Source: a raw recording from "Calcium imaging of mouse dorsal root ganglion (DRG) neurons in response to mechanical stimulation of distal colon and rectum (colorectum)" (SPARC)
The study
The authors image DRGs (T12 to S1) ex vivo, still connected to the colorectum, to characterise how colorectal sensory neurons respond to mechanical and chemical stimuli and where they lie in the ganglia.

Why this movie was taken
It is one of many recordings across ganglia, mice and stimuli, not chosen for what it shows. It films the S1 DRG of a female mouse (14.8 weeks, saline group). VGLUT2 sensory neurons express GCaMP6f (brighter when calcium rises); widefield. Only a small share of a ganglion's neurons serve the colon. The stimulus, inferred from the file name, is probably graded colorectal distension (15 to 60 mmHg); onset times are not recorded. Top: fluorescence as deposited, reduced in size. Bottom: same field, aligned, each spot's rise over baseline relative to its surroundings (black none, white 4%), lightly smoothed in space and time. It hides whole-field changes; focus shifts, movement or debris can light it up, and rings or crescents during shifts are probably dust. 175 frames over about 35 s (about 0.2 s apart, timed from this mouse's other recordings); one frame in 12 kept, so brief events can be missed. Scale unknown.

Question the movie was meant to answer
Do any neurons in this ganglion change their calcium signal during the recording, and if so, which and when?

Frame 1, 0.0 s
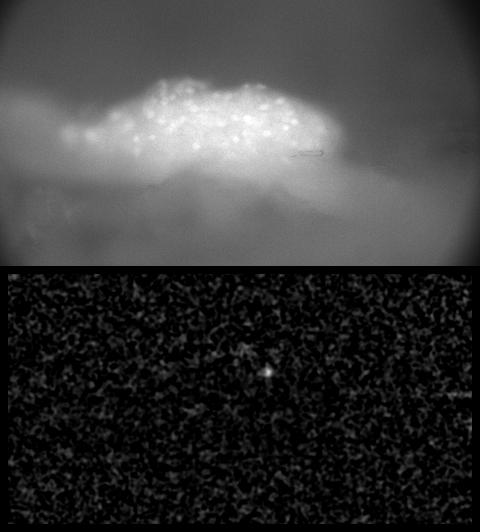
This S1 dorsal root ganglion houses the cell bodies of sensory neurons whose axons split, one branch running to peripheral tissue, including the colorectum, and the other to the spinal cord. Spikes started at stretch-sensitive endings in the gut wall travel past the soma and can invade it, opening voltage-gated calcium channels. GCaMP6f in the VGLUT2 neurons, which are mostly glutamatergic afferents, reports that calcium entry as a fast rise and a slower decay, typically over a second or so. The experiment probably distends the colorectum in steps to find which few somata receive its input.

At the start, the ganglion appears as a mound of many rounded, GCaMP-bearing somata, tapering at both ends into dimmer tissue that is probably nerve or root. Their steady brightness mixes indicator level, depth and resting calcium, so a bright soma is not necessarily an active one. Nearly all sit at baseline, but one compact, soma-sized spot in the upper part of the ganglion, right of its middle, is already above its own baseline and roughly overlies a visible cell body. That neuron probably has raised calcium, from spontaneous firing or a stimulus already under way; a single frame cannot separate these or exclude a small focus shift.

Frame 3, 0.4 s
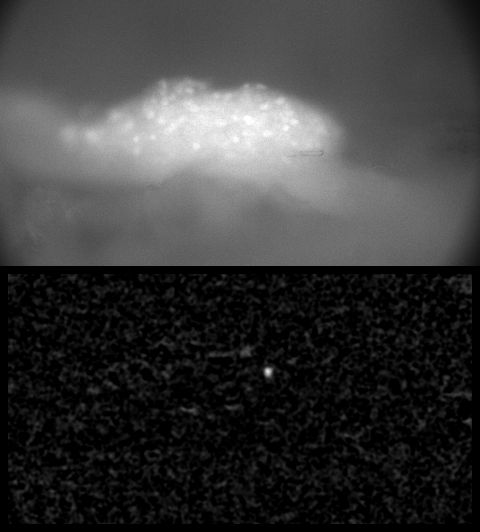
The same neuron holds its calcium above baseline, and no other soma clearly joins it. Its signal stays compact and in place over the same cell body, perhaps slightly stronger by 0.4 s, although temporal smoothing blends neighbouring frames and makes such a small gain uncertain. The persistence weakens the idea of momentary noise and favours a real elevation in one cell, because a focus shift or movement should also have lit many of its equally bright neighbours.

Calcium entry is probably keeping pace with or exceeding clearance by pumps and buffers, as expected if the soma is still being invaded by spikes. But 0.4 s is too short to separate continued firing from the slow tail of an earlier burst. The onset was not captured, so this activity cannot be tied to distension. The faint streaks elsewhere, some near the ganglion's upper margin, are elongated rather than soma-shaped and are probably slight tissue movement.

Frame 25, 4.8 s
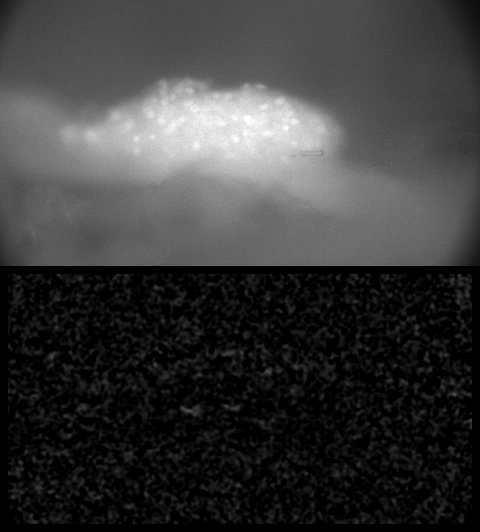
The active neuron loses most of its raised calcium: its signal fades over about four seconds, stays compact over the same soma, and by 4.8 s is down to roughly a third of its peak, close to noise. Bleaching or a focus change should have dimmed its equally bright neighbours too, so this supports the earlier reading of a real calcium elevation in one cell.

The loss is slower than GCaMP6f usually shows in DRG somata, where a transient returns to baseline within 1 to 2 s (PMC6513768). Either spikes kept invading the soma at a falling rate, or a large calcium load was cleared slowly by pumps, exchangers and mitochondria. The decline steepens after about 3.8 s, which would fit firing that thinned out late, but near the noise this is only a guess.

No other soma clearly turns on. The ganglion hardly moves over most of these seconds, so nothing suggests that the attached gut is being inflated while this cell is active. Its activity began before or at the start of the recording and may be spontaneous or the tail of an earlier stimulus. The faint crescents lower in the ganglion outlast it and are probably slight misalignment or dust.

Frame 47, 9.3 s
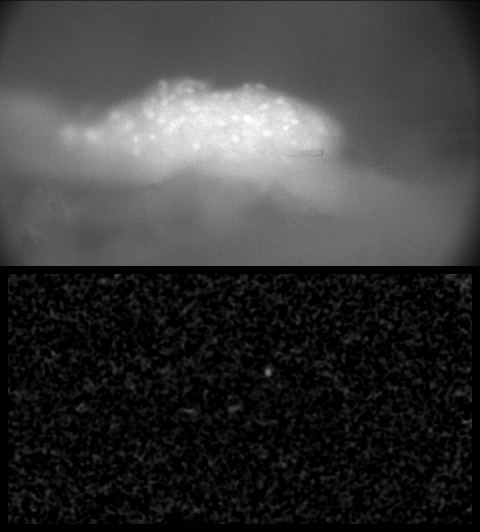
A second neuron switches on just as the ganglion makes a small shift, and probably responds to a stimulus pulling on the attached tissue. The tissue moves by a small fraction of a soma's width at about 5.0 s and is then roughly held; this neuron, low on the ganglion's opposite flank, rises from about 5.2 s, stays up to about 6.2 s, peaks again near 6.8 s and is close to baseline by 7.6 s. A smaller rise follows near 8.2 s. Calcium that comes and goes while the tissue is held is not what displacement would produce, so spikes probably invaded this soma in two bursts and then a last brief one. No distinct bright soma marks the spot, so it is probably a dim or deep neuron, though debris is not excluded.

The first active neuron makes a modest rise near 5.4 to 5.6 s, fades to baseline by about 8.2 s, and begins to rise again over the same soma between 9.1 and 9.3 s. Its small early rise coincides with the shift and with the second cell, which could be a shared input or coincidence. Its return about four seconds later has no new shift to explain it.

If the shift marks the first step of a colorectal distension, the second neuron follows it within about 0.4 s. One coincidence cannot establish that.

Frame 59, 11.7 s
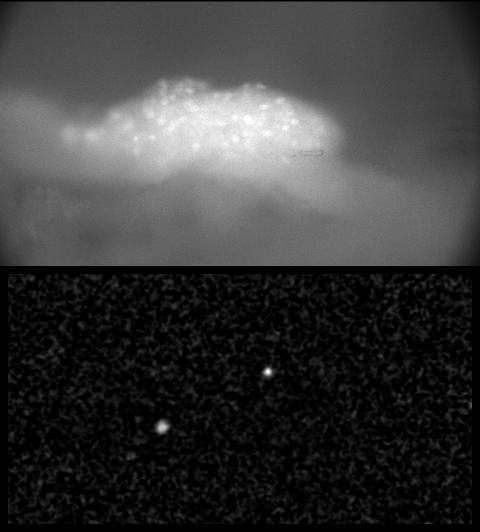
The first neuron enters a sustained burst, and the second fires again as the ganglion shifts for a second time. In the first, calcium climbs steeply from about 9.1 s to a peak near 10.1 s, then stays high over the same soma until 11.7 s, easing only slightly. A single brief burst should have decayed noticeably by then, so spikes probably kept invading the soma and renewing calcium entry. This climb starts some four seconds after the first shift and well before the second, so it follows neither onset.

The second neuron makes one small, brief rise near 9.9 s, is quiet from about 10.5 to 11.1 s, and is clearly up by 11.7 s at the site of its burst near 5.6 s. The ganglion moves at 11.3 to 11.5 s, roughly three times as far as the first time and about 6.5 s after it. A compact signal returning to one place makes debris less likely, and its broader, softer spot fits a deeper soma.

Two onsets of the second cell have now coincided with a shift. That favours a stimulus such as a distension step exciting this afferent, with the same pull moving the ganglion. The first cell's timing fits spontaneous firing, or a response unrelated to the onsets, better.

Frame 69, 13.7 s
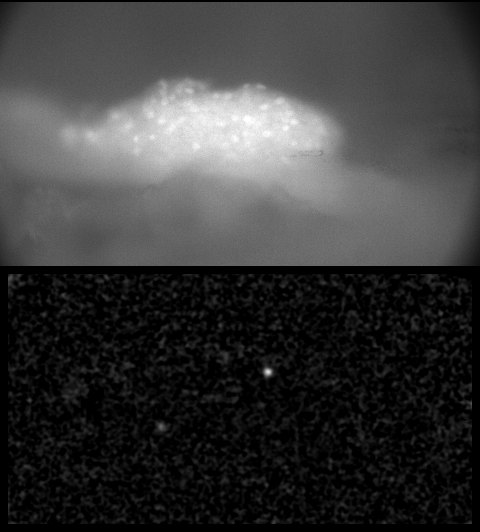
The second neuron fires two strong bursts in quick succession and then loses most of its calcium, while the first keeps its calcium high. The second cell peaks near 11.9 s, dips slightly, peaks again near 12.9 s and falls to about a third of that by 13.7 s, still above baseline. Spikes probably renewed calcium entry for a second or so and then became sparse, leaving pumps, exchangers and buffers to clear the load. The ganglion stays in its shifted position throughout, so the fall belongs to the cell and not to the tissue moving back.

The first neuron stays up over the same soma, only slightly weaker, so its elevation now exceeds four seconds. If it clears calcium about as fast as the second cell does, this needs continued firing rather than one slow decay.

If the held shift reflects a maintained distension, the second cell starts promptly and then declines during the hold, as an adapting stretch-sensitive afferent would. The first, already active before this shift began, shows no clear step at its onset and is probably driven by something else. No third soma clearly joins: the diffuse patch near the ganglion's tapered end travels beside a dark shadow and is probably drifting debris.

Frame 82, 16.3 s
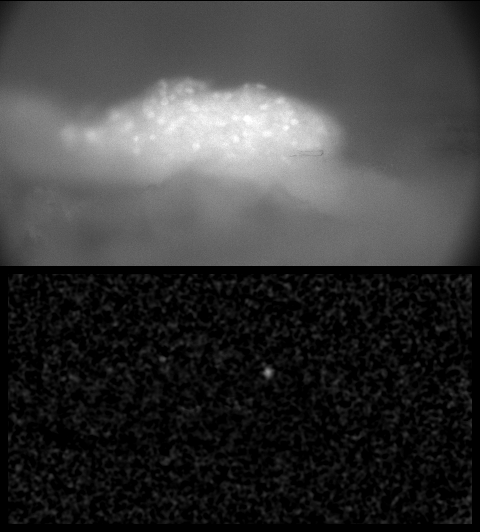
The second neuron keeps firing in short bursts while the tissue stays displaced, then falls silent as it moves back; the first slowly loses calcium. The second cell's calcium rises to similar heights near 14.3 and 15.3 s, falling about halfway between them, and is lost in the noise by about 16.0 s. Each rise probably reflects one or a few spikes, a small load largely cleared within half a second or so. The ganglion returns toward its earlier position from about 16.3 s, after roughly five seconds, so this cell's activity falls almost entirely within the displacement. A strong initial response followed by a few late bursts fits an afferent that adapts to a held stretch but does not stop at once.

The first neuron stays up over the same soma but weakens from about 14.5 s, some five seconds into its elevation. Its firing is probably slowing, through adaptation or a waning drive, although slow clearance of a large load could contribute. It changes little as the tissue begins to return.

A faint spot among somata near the ganglion's upper margin recurs from 14.9 s, but it is too close to noise and movement streaks to count as a third responder.

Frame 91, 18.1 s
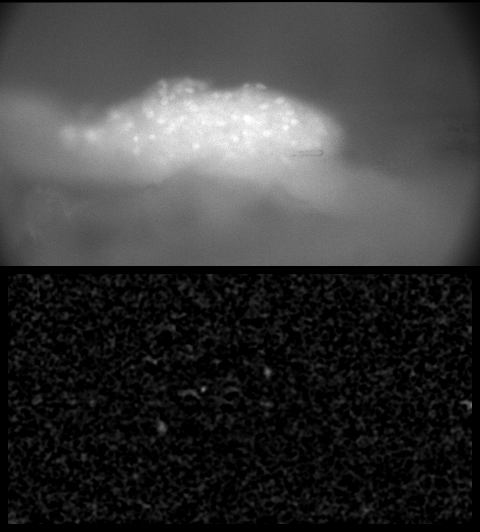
The second neuron stays silent while the ganglion rests near its earlier position and fires again as it shifts for a third time, while a possible third cell appears in between. The second cell's calcium is at baseline from about 16.1 to 17.7 s and clearly up by 18.1 s; the tissue starts to move at about 17.9 s, some 6.5 s after the previous shift. Three onsets at three shifts make chance an unlikely explanation and favour an afferent excited by repeated distension steps, though direct traction on its nerve could also excite it.

The first cell's signal fades over the same soma but is still detectable at 18.1 s, nearly nine seconds after this elevation began. It declined through the pause as well, so its firing does not follow the shifts.

The third candidate, in the middle of the ganglion, is absent at 16.9 s, up by 17.3 s, strongest near 17.5 s and about half that by 18.1 s. A fast rise and slower decay fit one brief burst. The rise precedes the shift, and the spot keeps its place in the tissue as the crescents flip around it, so neither movement nor dust on the optics easily explains it. It is smaller and sharper than the other two signals, so a small soma is possible, but a speck on the tissue is not excluded.

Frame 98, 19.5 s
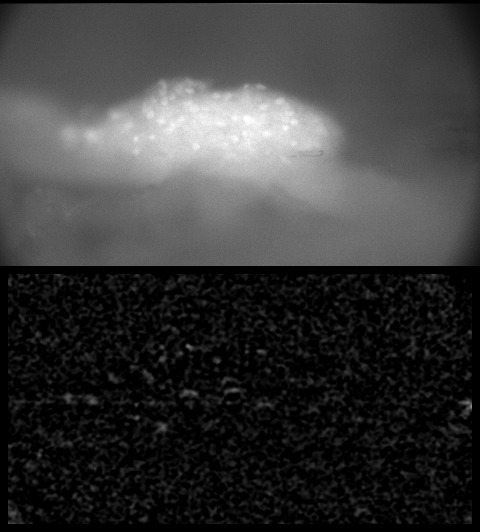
The first neuron's calcium falls toward the noise, ending an elevation of about ten seconds. Its signal makes a last small rise over the same soma near 18.9 s and is barely detectable by 19.5 s. Spikes probably became too sparse to outpace clearance, although a focus change in this interval may have hastened its apparent loss.

The second neuron stays active while the tissue is displaced: its calcium dips near 18.5 to 18.7 s, recovers to a peak near 19.1 s and is only slightly lower at 19.5 s, consistent with another short burst that continues at a low rate. The third candidate decays gradually, to about a third of its peak by 18.5 s and into the noise by about 19.3 s. A single fast rise with a decay of over a second is what one brief burst should give, but without a second event it remains unconfirmed.

Many bright somata, including the pair at the tapered end and several near the upper margin, brighten weakly together from about 18.3 s, and so does a patch at the edge of the field where no somata lie. This is displacement or refocusing rather than recruitment of many afferents. The shift is about half as far again as the second one, so three shifts of growing size at 6.5 s spacing now fit graded distension steps pulling on the ganglion.

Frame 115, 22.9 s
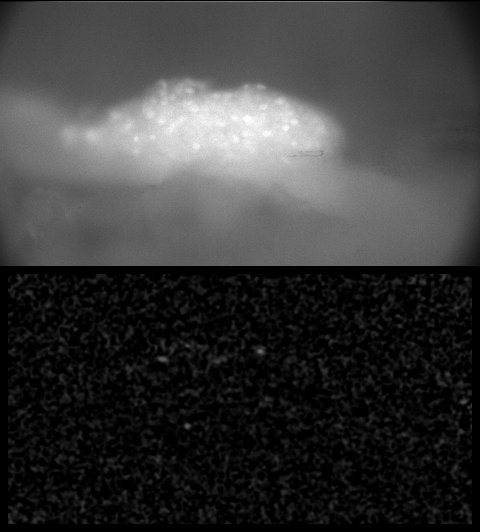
The second neuron fires another strong burst late in the third displacement, then falls silent before the tissue returns, while the first shows no clear activity. The second cell's calcium climbs from about 19.7 s to a peak near 20.5 s, drops to about a quarter of that by 21.3 s and is near the noise by about 21.7 s. Spikes probably kept calcium entry going for most of a second and then stopped, letting pumps and buffers clear most of the load in about a second. The cell therefore does not fire steadily through a held pull: it starts promptly, fires in bursts and drops out before the end.

The weak, shared brightening of many somata persists through 22.5 s and largely vanishes with the crescents by 22.9 s as the ganglion slides back, after a hold of just under five seconds. That joint disappearance again points to displacement rather than afferent firing.

A small spot appears beside the second neuron's site from about 22.3 s, before the tissue moves back, and is still there at 22.9 s with no distinct soma beneath it. At 22.9 s a faint spot also remains over a soma at the upper margin, right of the ganglion's middle. Neither counts as a response unless it persists.

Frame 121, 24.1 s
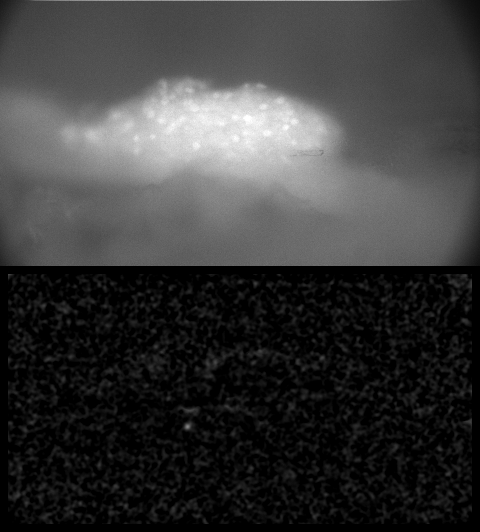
A possible fourth active neuron strengthens low on the ganglion, beside the second neuron's site, while the tissue is close to its earlier position. The small spot already present at 22.9 s grows until about 23.7 s and is only slightly weaker at 24.1 s. If it is a neuron, calcium entry has outpaced clearance for more than a second, so several spikes probably invaded the soma rather than one. This slow climb differs from the second neuron's abrupt onsets, and it falls between displacements rather than at the start of one.

The spot lies a few soma widths from the second neuron, much farther than any image shift so far, so it is not that cell displaced. It also kept its place in the tissue as the ganglion slid back near 22.9 s, so dust on the optics does not explain it. No distinct soma marks it, so it could be a dim or deep cell, or debris on the tissue.

The second neuron is at baseline throughout this pause, as it was between the earlier displacements. The faint spot over the upper-margin soma fades into the noise by about 23.5 s, so it gives no support for activity there. The first neuron shows no new elevation.

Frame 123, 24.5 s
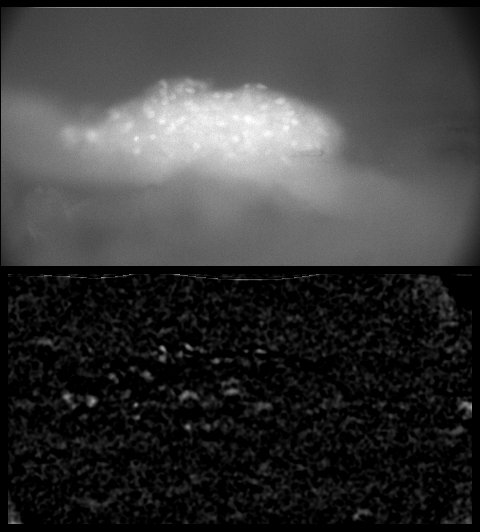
The ganglion shifts for a fourth time between 24.3 and 24.5 s, so the sudden brightening of many somata is unlikely to be a wave of firing. The pair at the tapered end, cells along the upper margin and several in the middle rise within a frame or so, many as crescents or paired arcs. Focus changes unevenly: some low-lying somata blur while one nearer the tapered end stays crisp, so depth or tilt probably changed. This is the largest shift so far, more than twice the third, and it begins about 6.5 s after it. Four shifts at nearly even spacing and of growing size are what colorectal distension raised in steps would do to attached tissue, and an accidental disturbance would hardly repeat so regularly. Some real calcium rises could be hidden underneath.

The possible fourth neuron holds its signal in place through 24.3 s, before the jump, so this movement did not create it. It is slightly weaker at 24.5 s, but the refocusing prevents reading that as calcium clearance. Neither the first nor the second neuron shows a recognisable new burst yet; the second has so far started within about half a second of each shift.

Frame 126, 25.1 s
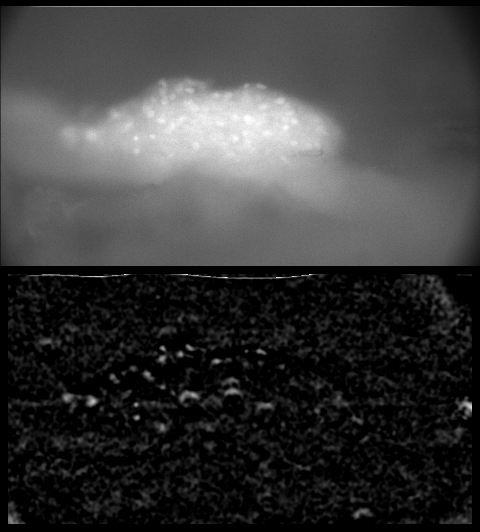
The second neuron starts firing again about half a second after the fourth shift. Its soft, compact spot low on the flank is absent at 24.5 s, detectable at 24.7 s and clearly up at 24.9 and 25.1 s, at its earlier site. Refocusing alone could light a spot now, but the same cell has begun after every one of the four shifts and stayed silent in the pauses between them, so renewed calcium entry is the better explanation. An afferent that answers even the smallest step would have a low threshold for stretch.

The shared brightening of the other somata is still best explained by movement. The ganglion stays displaced, the tapered-end pair and the cells along the upper margin hold or slightly strengthen together through 25.1 s, and similar patches persist outside the ganglion, where there are no visible somata to fire. A held displacement fits a maintained distension.

The possible fourth neuron's signal sinks close to noise by 25.1 s, through calcium clearance or defocus. The first neuron shows no clear activity, so it does not answer this largest step.

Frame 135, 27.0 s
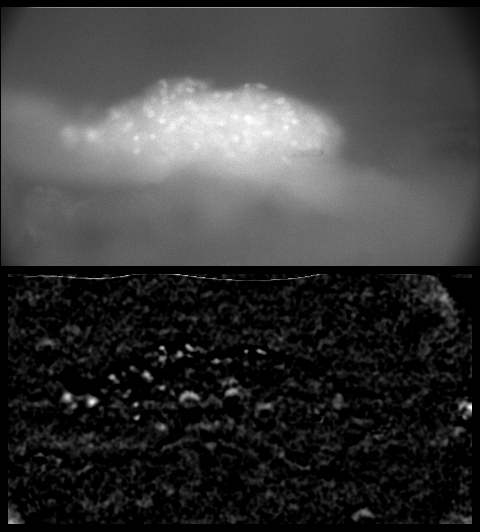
The second neuron completes one brief burst and begins another while the ganglion stays displaced. Its soft, compact signal low on the flank falls from 25.1 s, sits low but not quite at baseline from about 25.5 to 26.4 s, and is clearly up again at the same site by 26.8 s and at 27.0 s. The movement-linked pattern in the other somata stays up throughout and shows no such dip, so a signal that comes and goes here is better explained by calcium entering with a few spikes and then being cleared. This supports the reading that it was firing after the shift: within a held pull it fires in separate bursts, as it did during the earlier ones.

The tapered-end pair, the upper-margin cells and the mid-ganglion arcs stay bright together for nearly two seconds, the pair still strengthening slightly, without the staggered decay expected of separate bursts. They therefore still fit a held change in position or focus. A faint patch at the ganglion's far end becomes slightly more compact, but remains near noise. Neither the first neuron nor the possible fourth shows recognisable activity.

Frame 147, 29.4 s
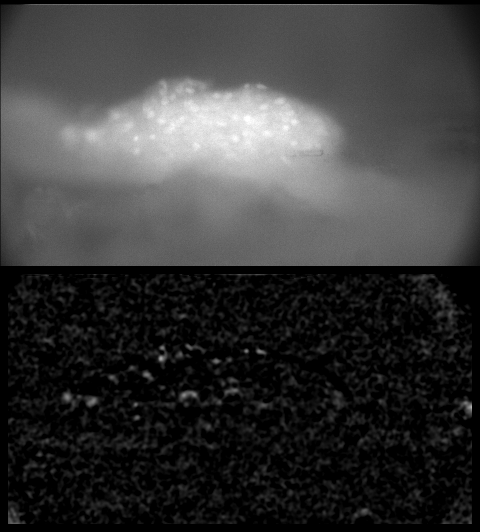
The second neuron fires its strongest burst of this displacement and then stops at about the time the pull ends. Its rise at 27.0 s falls by more than half by 27.6 s. Calcium then climbs at the same site from about 27.8 s, peaks near 28.6 s, is a little over half of that at 29.0 s and is close to noise by 29.4 s. The movement-linked somata hold steady until 29.2 s, so refocusing does not explain the rise or most of the fall. Spikes probably renewed calcium entry for most of a second, and pumps and buffers then cleared most of the load in about 0.8 s, much as after its earlier bursts.

Between 29.2 and 29.4 s the tapered-end pair, upper-margin cells and mid-ganglion arcs begin to dim together. Separate afferents would not be expected to clear calcium in step, so the tissue is moving back toward its earlier position. The displacement lasted just under five seconds, like the second and third, which fits the release of a timed distension step. The last part of the second neuron's fall overlaps this return, so its final loss is less certain than its peak. The first neuron and possible fourth show no recognisable activity.

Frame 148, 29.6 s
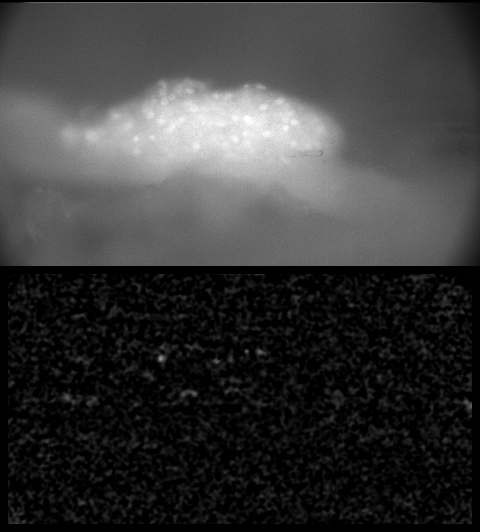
The ganglion is settling back toward its earlier position, and the shared signal in its somata drains away with that movement rather than through calcium clearance. Within 0.2 s the tapered-end pair, the upper-margin cells and the mid-ganglion arcs all weaken together, and so do patches at the field's edges where no somata exist. Neurons ending separate bursts would not be expected to fade in step with cell-free areas. This supports the earlier reading that the brightening since 24.5 s came mainly from displacement or refocusing. A return after just under five seconds, as in the two displacements before it, suggests that a distension step was released.

One compact spot, among the clustered somata at the upper margin toward the tapered end, fades less than its neighbours. It could be a neuron with modestly raised calcium that the movement had masked, but it was already up with the others at 29.4 s, so incomplete realignment is equally likely. Persistence after the arcs vanish would favour calcium. The second neuron is at baseline as the pull ends, as it was after the earlier releases, and the first shows no new burst.

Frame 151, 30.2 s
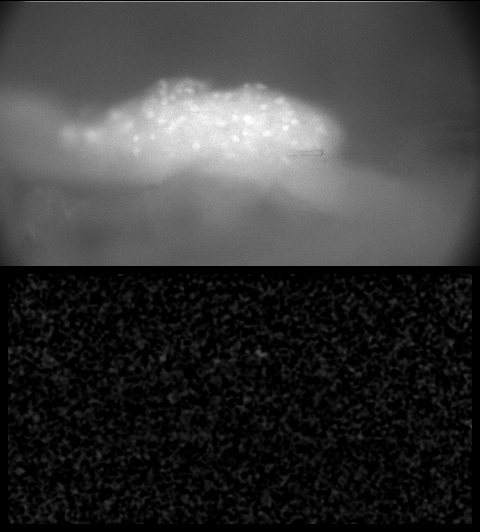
The ganglion is almost back at rest: the shared signal in its somata drains away by 30.2 s, and no neuron shows a clear new burst. The tapered-end pair and mid-ganglion arcs fade step by step from 29.6 to 30.0 s, along with the patch at the cell-free edge of the field, so this is the tissue finishing its return rather than many afferents clearing calcium. The compact spot among the upper-margin somata toward the tapered end weakens sharply between 29.8 and 30.0 s and is now close to noise. It did not outlast the arcs, so incomplete realignment explains it better than a masked response.

One faint signal remains over somata at the upper margin, right of the ganglion's middle, where a similar spot appeared near 22.9 s as an earlier movement subsided. A small calcium rise is possible, but appearing twice after a shift suggests residual misalignment. The first and second neurons are quiet at this sensitivity, which cannot exclude sparse spikes.

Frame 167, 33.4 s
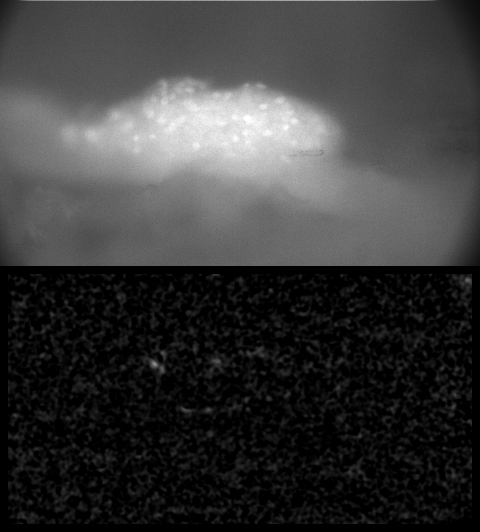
Neither established neuron shows a recognisable new burst while the ganglion rests after the last displacement. One spot among the clustered somata at the upper margin, toward the tapered end, grows slowly, but slight movement explains it better than calcium. It emerges between about 31.0 and 31.8 s, is compact by 32.4 s and stays in place through 33.4 s. If it were a neuron, two seconds of elevation would need repeated spikes or slow clearance after a burst.

Several things argue against that. The same place lit briefly near 11.5 and 17.9 s, each time just as the ganglion began to shift, so it is sensitive to displacement. The spot falls in the dim gap beside bright somata rather than on one, where a small offset would raise the signal, and it has a small tail. A thin crescent mid-ganglion and a faint patch at the upper margin grow over the same period, so the ganglion is probably drifting slightly again. It therefore does not count as a responder.

The faint signal at the upper margin right of the middle flickers and is near noise by 33.4 s, favouring residual misalignment. The second neuron's silence is informative: with the tissue near its resting position it has no bursts, as in the earlier pauses.

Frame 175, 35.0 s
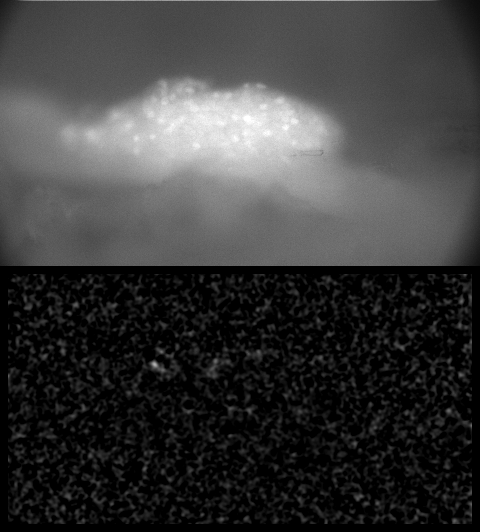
The ganglion ends the recording at rest, with no recognisable new burst in either established neuron. The compact spot among the clustered upper-margin somata toward the tapered end holds its place through 35.0 s, for more than three seconds in all, and is still strengthening slightly. The mid-ganglion crescent breaks up from about 34.0 s, but the spot still has a tail and lies beside somata rather than on one, where it lit at earlier shifts. A held offset of the tissue remains its best explanation. The faint signal nearer the middle of the upper margin is diffuse and changes shape, unlike one filled soma.

Overall, two neurons show repeated calcium rises, and they differ in what drives them. The second fired during all four displacements of the ganglion and was silent before, between and after them, so it is probably an afferent excited by graded distension, with a threshold low enough for the first step. The first was active before any shift, began its long elevation midway between two shift onsets, and ignored the largest one, so it is probably spontaneously active. The stimulus times are inferred from tissue movement, not recorded, and direct traction on the nerve could also have driven the second cell.

